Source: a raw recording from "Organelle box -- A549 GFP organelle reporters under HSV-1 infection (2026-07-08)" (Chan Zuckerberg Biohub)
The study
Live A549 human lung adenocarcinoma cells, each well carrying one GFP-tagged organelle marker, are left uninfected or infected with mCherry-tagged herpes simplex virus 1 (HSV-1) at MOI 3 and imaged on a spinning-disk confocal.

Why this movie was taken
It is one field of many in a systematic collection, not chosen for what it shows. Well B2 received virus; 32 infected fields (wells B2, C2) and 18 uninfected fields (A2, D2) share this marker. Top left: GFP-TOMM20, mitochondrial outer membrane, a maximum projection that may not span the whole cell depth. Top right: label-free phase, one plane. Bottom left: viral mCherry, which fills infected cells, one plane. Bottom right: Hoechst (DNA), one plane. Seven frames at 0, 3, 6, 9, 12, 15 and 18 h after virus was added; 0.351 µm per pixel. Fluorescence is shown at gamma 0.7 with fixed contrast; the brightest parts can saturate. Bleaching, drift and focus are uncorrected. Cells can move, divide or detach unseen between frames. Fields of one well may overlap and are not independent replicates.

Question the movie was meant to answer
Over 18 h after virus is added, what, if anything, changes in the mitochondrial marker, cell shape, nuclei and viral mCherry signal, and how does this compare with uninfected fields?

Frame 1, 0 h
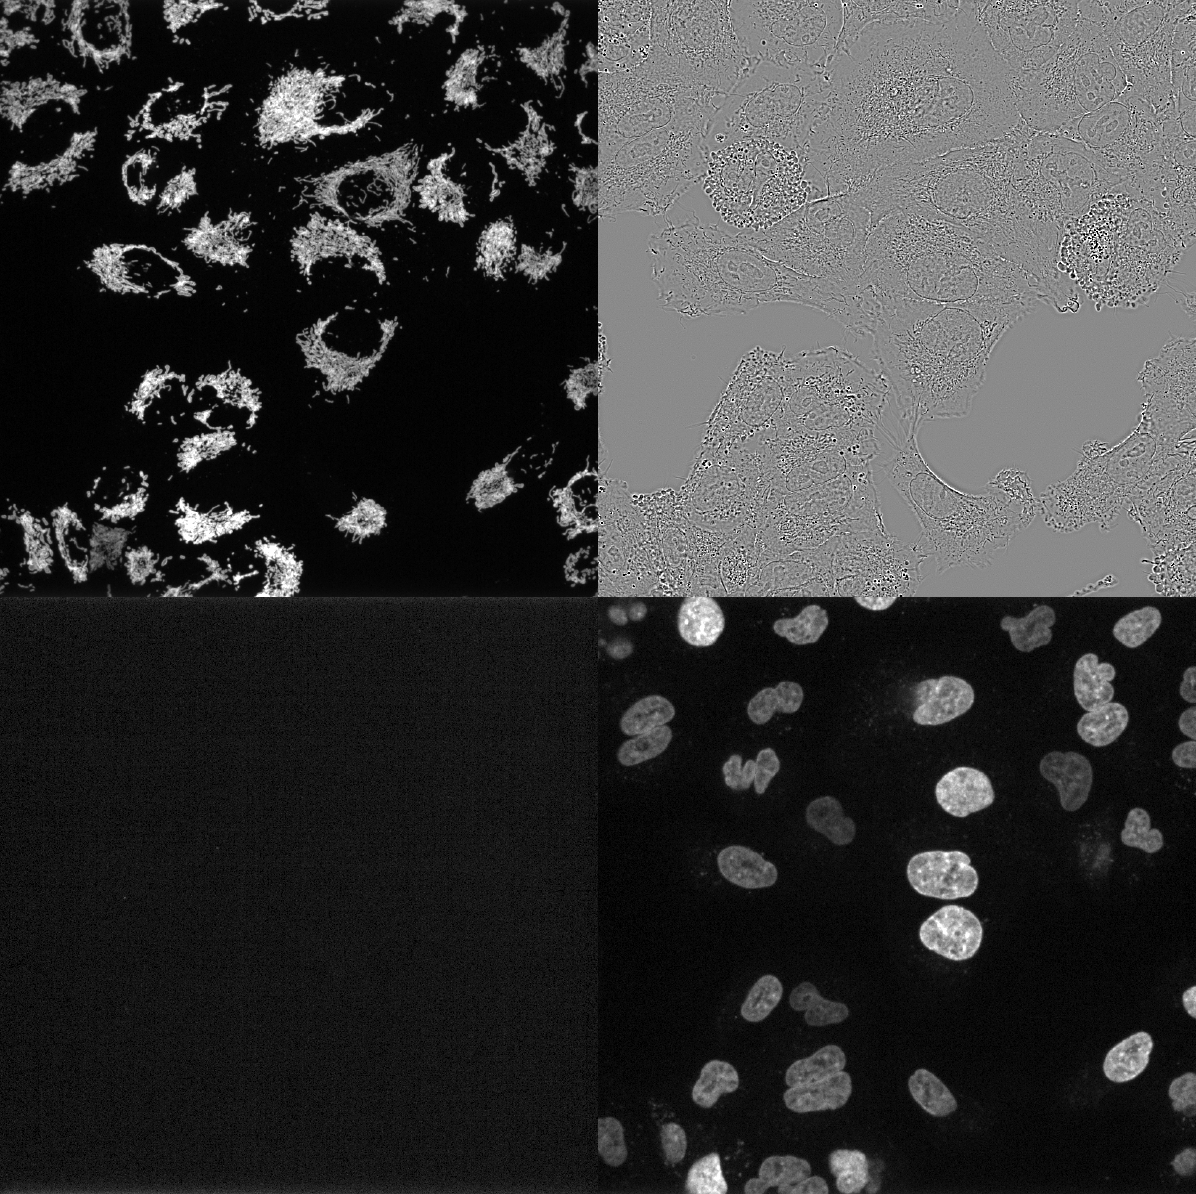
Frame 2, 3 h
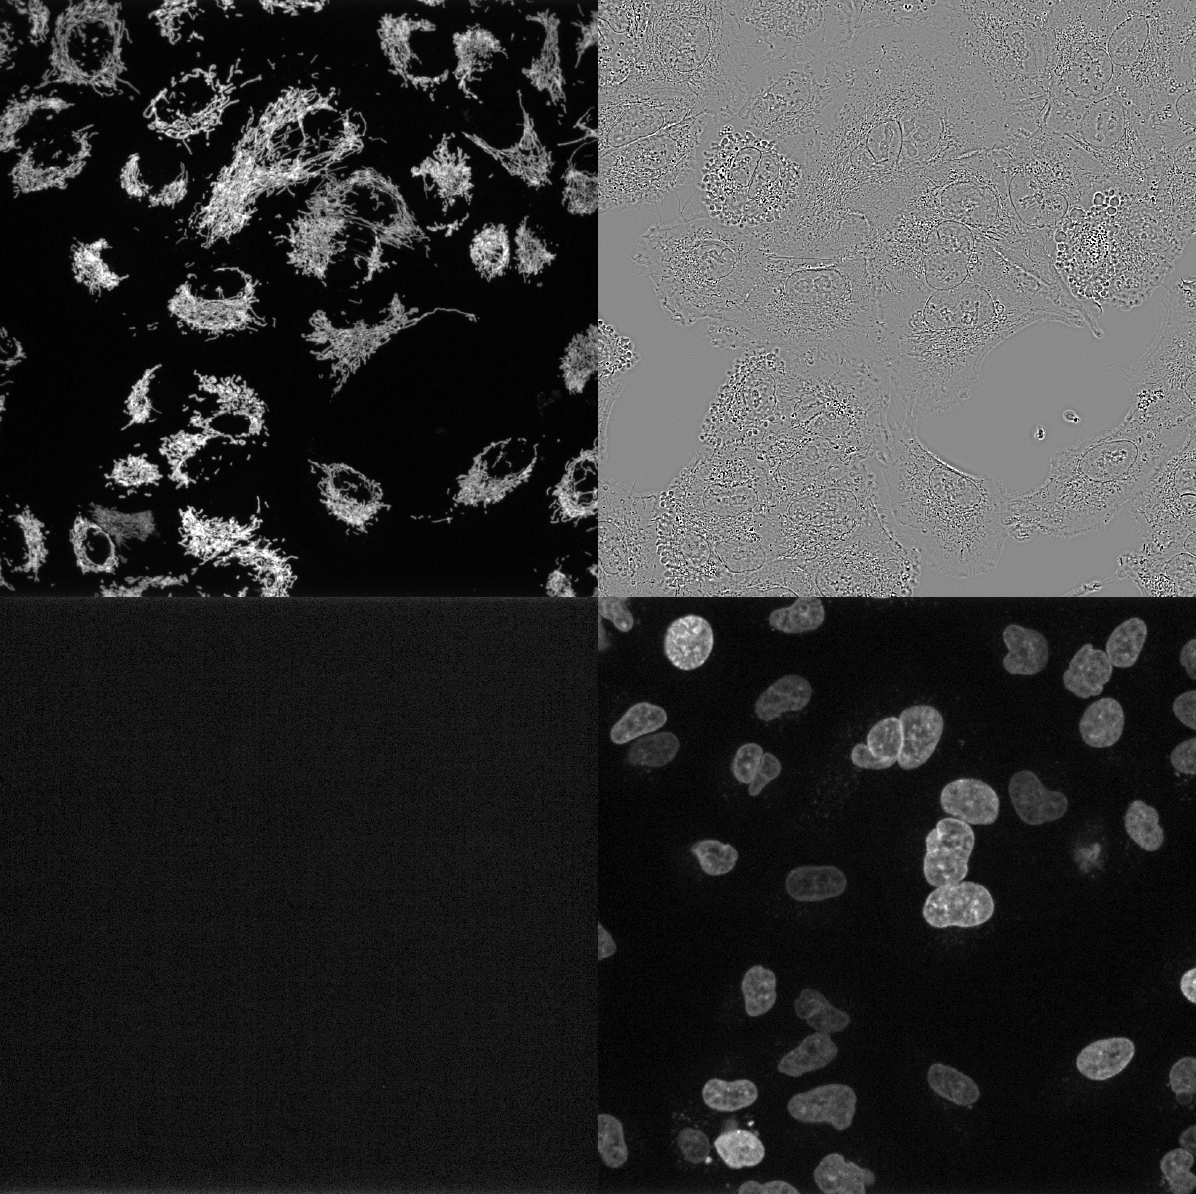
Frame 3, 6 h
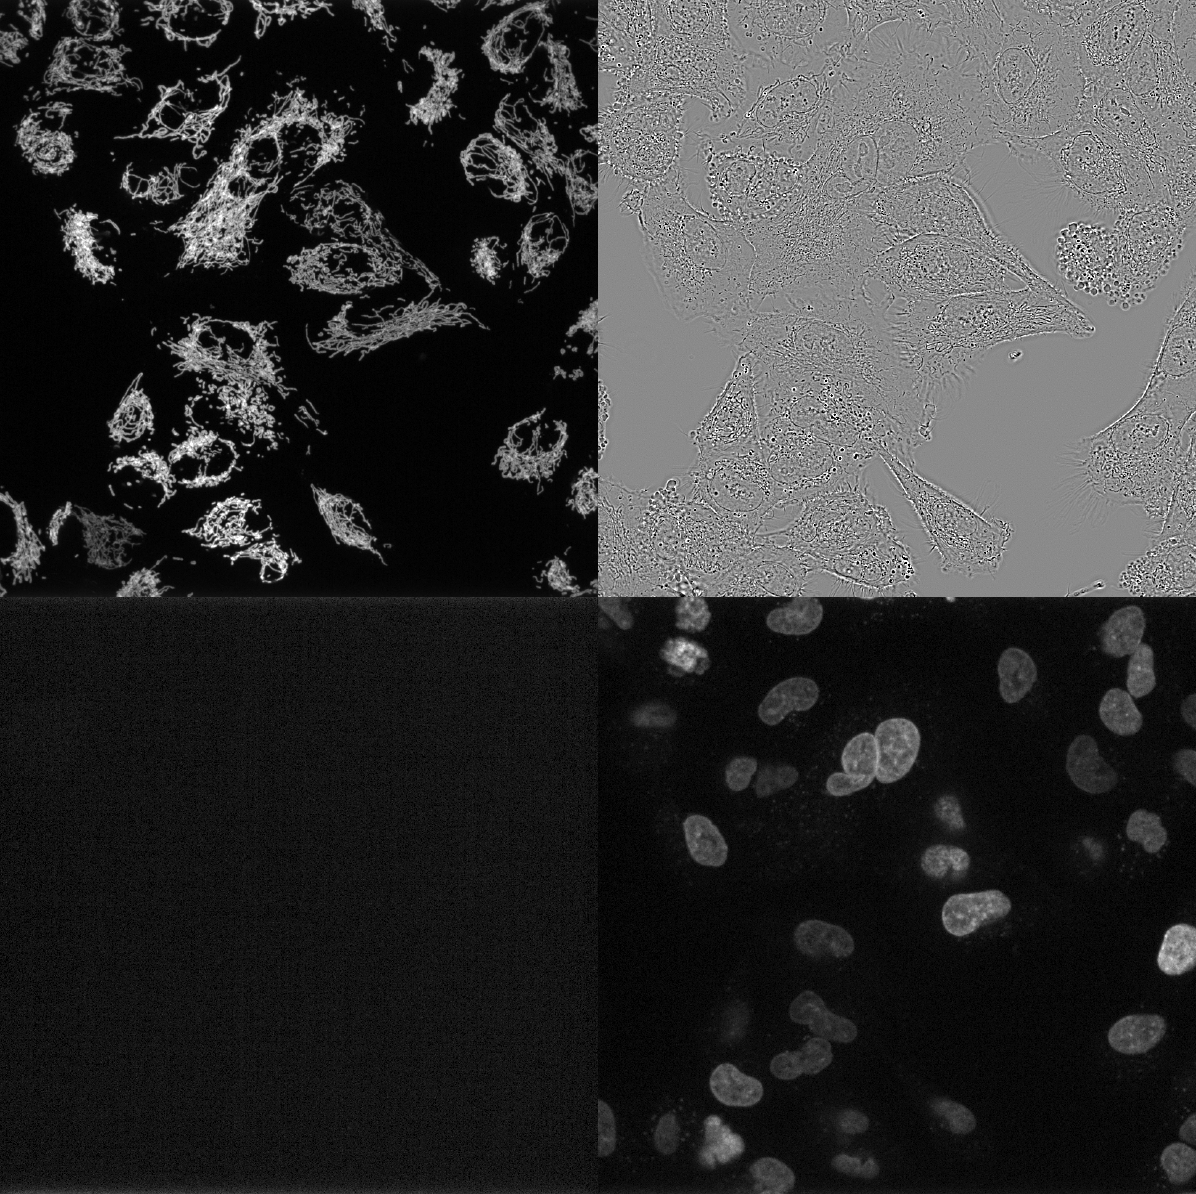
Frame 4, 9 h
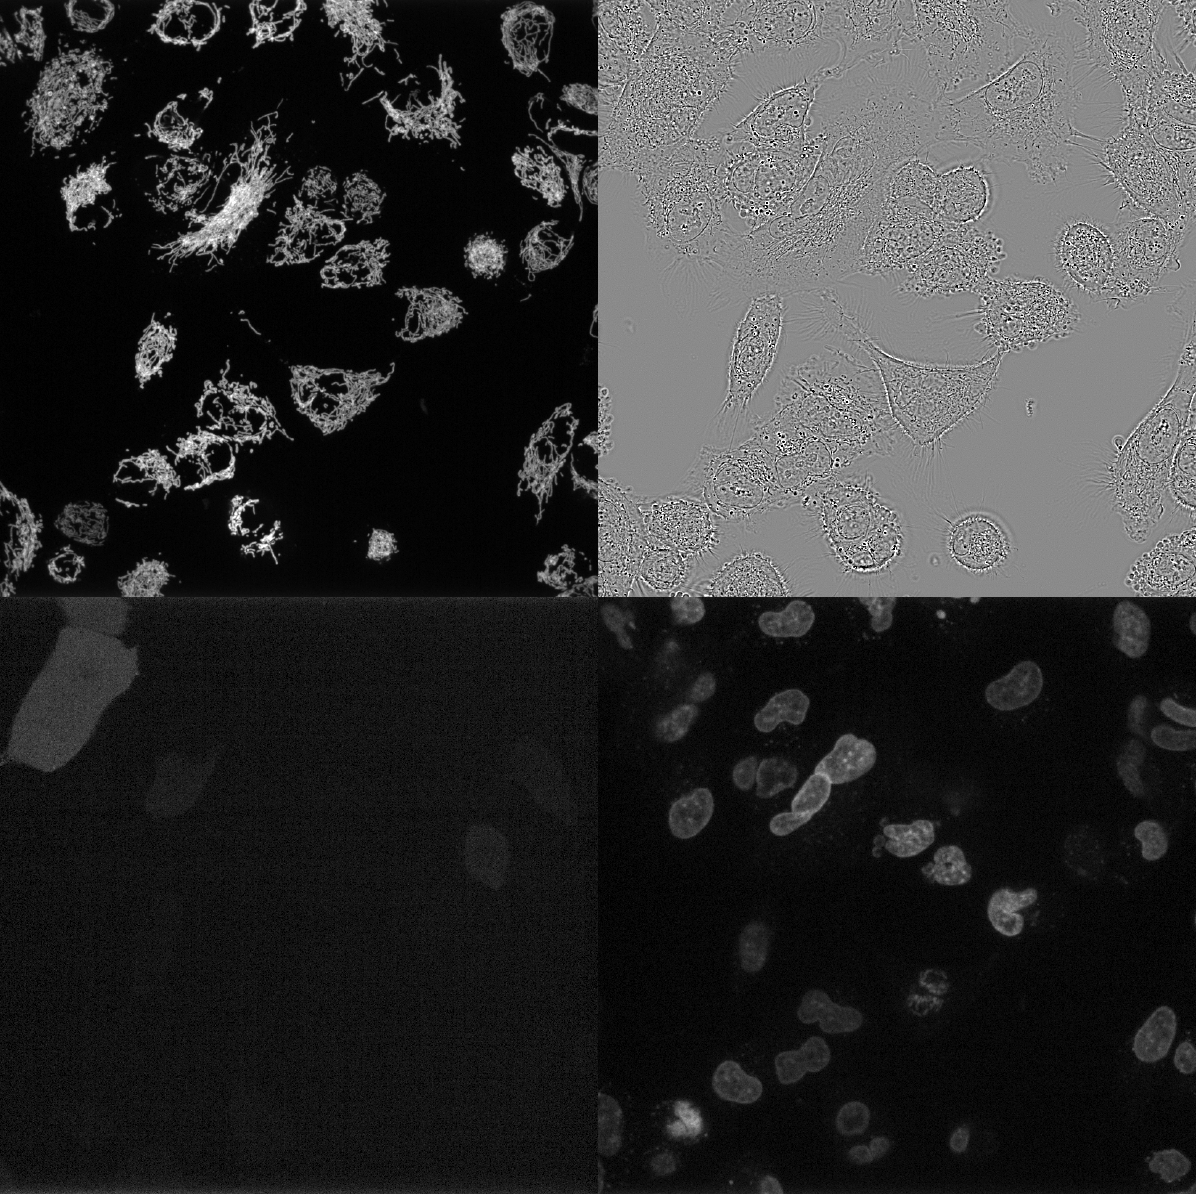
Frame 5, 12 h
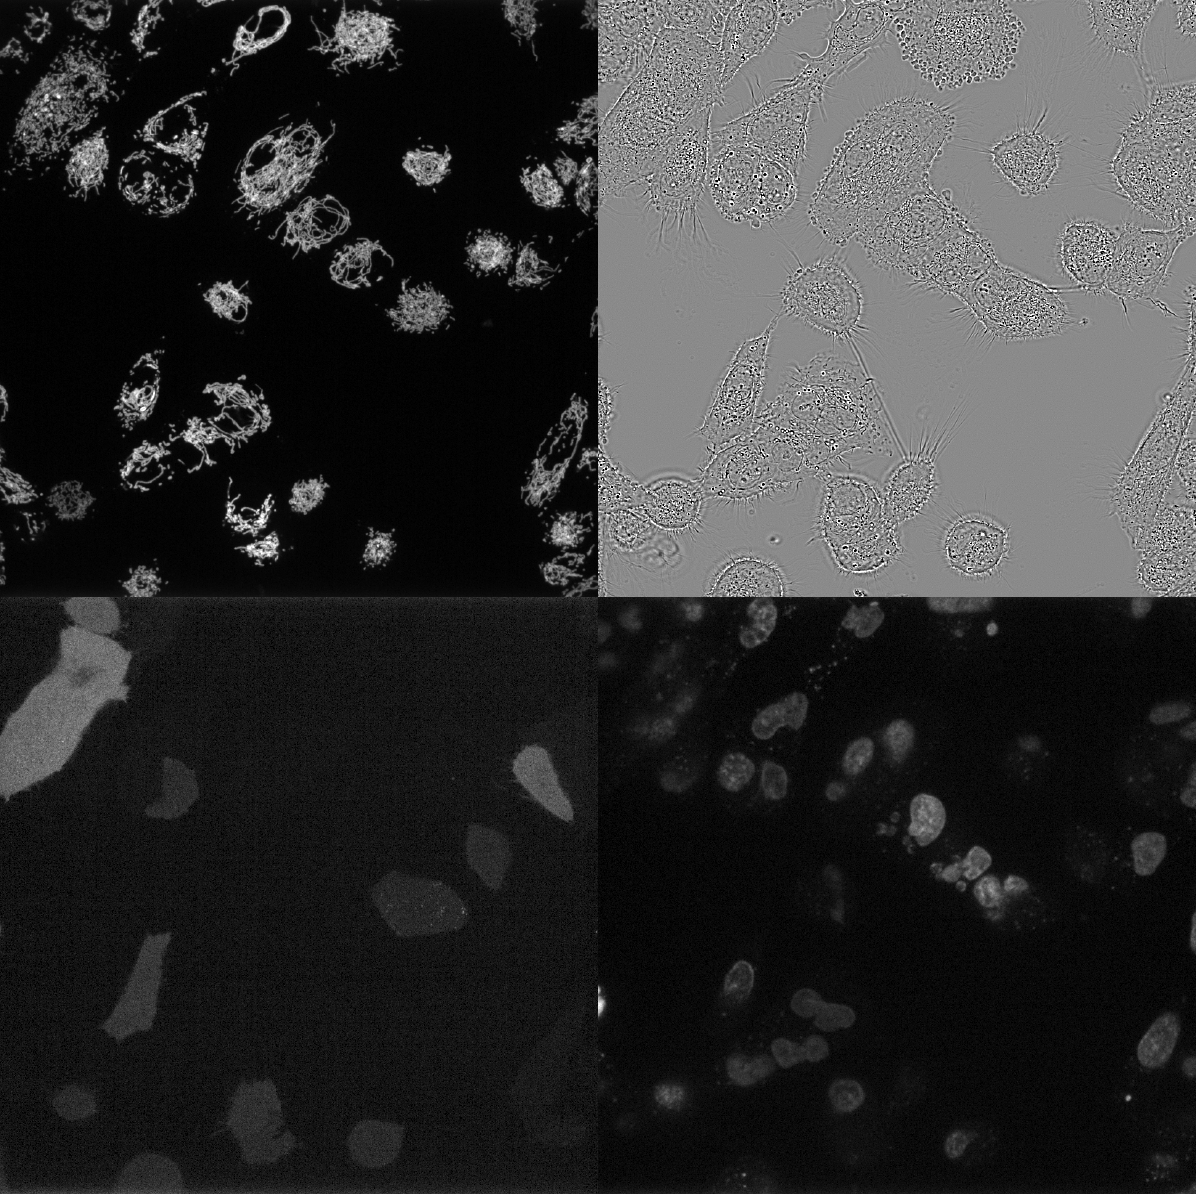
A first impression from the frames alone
Mitochondria appear to pass through two opposite phases: early elongation before detectable mCherry, then late fragmentation. Seen: dense rods at 0 h open into long, separate, parallel tubules by 6 h. Many cells then show short pieces, beads or clumps by 15-18 h. The recorded free-end measure falls from 9.3 to about 7.5 per 35 µm of network at 6-9 h and rises to about 11 at 18 h. Three infected fields share this pattern and the three uninfected fields examined stay near 9-10. Known: HSV-1 has been reported to elongate mitochondria in one cell type and fragment them in another. Inference: these may be successive stages in the same cells, with a stress-like hyperfusion or block of fission first and fission or swelling later. Rounding and overlap in the projection bias the measure.

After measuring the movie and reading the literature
Mitochondria lengthen early, then shorten, in virus-treated cells
In lung cells given herpes simplex virus, mitochondria in most followed cells became longer by 6 hours, before the virus's red signal appeared, and shortened again later, but followed uninfected cells shortened late just as often, so only the early lengthening clearly sets the virus wells apart.

The part that failed comes first. If infection drove a late fragmentation, linked cells in virus wells should shorten their mitochondria after 6 h more often than control cells. They did not: 37 of 47 infected and 18 of 21 control cells became more bead-like. Cells with the full dip and rise were 14 of 23 infected and 5 of 15 control, a difference these numbers cannot separate. At 18 h, free-end density in infected fields is no higher than at 0 h or in controls. The first reader's late rise above controls was not reproduced.

The early phase stands. At 0 h mitochondria are short rods packed beside the nucleus; by 6 h they are long, separate threads in all three infected fields, from two wells. Free ends fell in 45 of 55 linked infected cells against 23 of 43 controls, and a shape measure that does not count ends agrees, 47 of 55 against 25 of 43. Among cells that kept their area it was 31 of 36 against 22 of 36. One control field, A_2_7, leans the same way, so controls are not flat.

Some evidence still links the late change to infection. Averaged over less crowded areas, the increase in bead-like shape is larger in all three infected fields than in any control. Within infected fields, cells with more mCherry have more bead-like mitochondria at every time from 9 to 18 h after adjusting for cell area and shape, though the link is weak in several. Areas without mCherry stay elongated to 15 h, on few areas. Against this, one spindle-shaped cell that broke up its network at 15-18 h without rounding had mCherry near background.

Projection is a real concern: a maximum projection of rounding cells overlaps their mitochondria, and my tiles and automatic links are excerpts. The flat-cell result makes it unlikely as the source of the early change; it may add to the late one. Dimming and noise are too small, and images sharpen, so defocus is unlikely.

The cause is untested. Infection is the likeliest reason for the elongation, about 70%, but the record does not say whether controls were mock-inoculated. Fusion and fission were not measured.

The nearest paper, PMC11045090, measured elongation at 4-12 h and cites fragmentation after 18 h. What remains new is the live A549 sequence, with elongation before mCherry; its infection-specific second half is unproven.

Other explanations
1. Inoculation or medium effect in virus wells only. For: field-wide, starts by 3 h, precedes mCherry; the record does not state mock treatment. Against: still present in mCherry-negative tiles at 15 h (few). About 25% for the early phase.
2. Culture ageing, crowding or light exposure. For: linked control cells also become more bead-like late (18/21) and control ends rise. Against: bead change per tile is larger in infected fields, and mCherry correlates within fields. About 30% as main cause of the late phase; it does not explain the early dip.
3. Rounding and projection overlap. For: mCherry-high cells are often round. Against: early change holds in flat cells (31/36 vs 22/36); mCherry correlation survives adjustment for area and shape; one flat spindle cell breaks up. About 10% for the late phase.
4. Focus, dimming, saturation. Checks argue against. About 3%.
5. Loss or replacement of cells. Linked cells show the cycle, but only 23 infected cells linked throughout, a selected minority. About 5%.

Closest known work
Nearest: PMC11045090 (opened in passages). HSV-1 elongates mitochondria at 4-12 h (2.0 to 2.8-2.9 µm), and its discussion, citing earlier work, places fragmentation later, after 18 h. The order is therefore in print as a synthesis. Differs: separate samples at each time and other cell lines. Left as new here: early elongation in live A549 cells before mCherry; both shapes in 14 of 23 linked cells, not shown to be infection-specific. Its X-ray counts alone suggested the opposite order, which it attributes in part to segmentation.
PMC9262197 (opened): elongated, branched mitochondria in infected U2OS.
PMC7948757 (opened): TOM20 networks elongated in HFF, by viral stage, fixed to 9.5 h.
PMC8609356 (opened): fragmentation at 18 h in THP-1; discusses hyperfusion in a mouse model.
PMC13585023 (opened): smaller mitochondria at 16 h, fusion inhibited; no early elongation in the passages read.
PMC11369692 (opened): live HSV-1 imaging of calcium, ROS and position, not length.
PMC8516216 (opened): other viruses, actinomycin D and UV elongate mitochondria.
PMC13548010 and PMC9366835 (opened): no HSV-1 two-phase description in the passages read.

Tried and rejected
First skeleton was too permissive (about a third of its pixels were branch points): dip but little recovery. Strict threshold traced only isolated filaments: dip persisted, but controls rose late and A_2_7 dipped at 6 h. Intermediate threshold used. Component lengths depended on threshold and density and were not relied on. My first draft treated the late phase as separating infected from control on tile data alone; cell linking did not support that, and the claim was narrowed. The first reader's absolute values could not be reproduced. Five other movies were opened, of 32 infected and 18 uninfected fields.

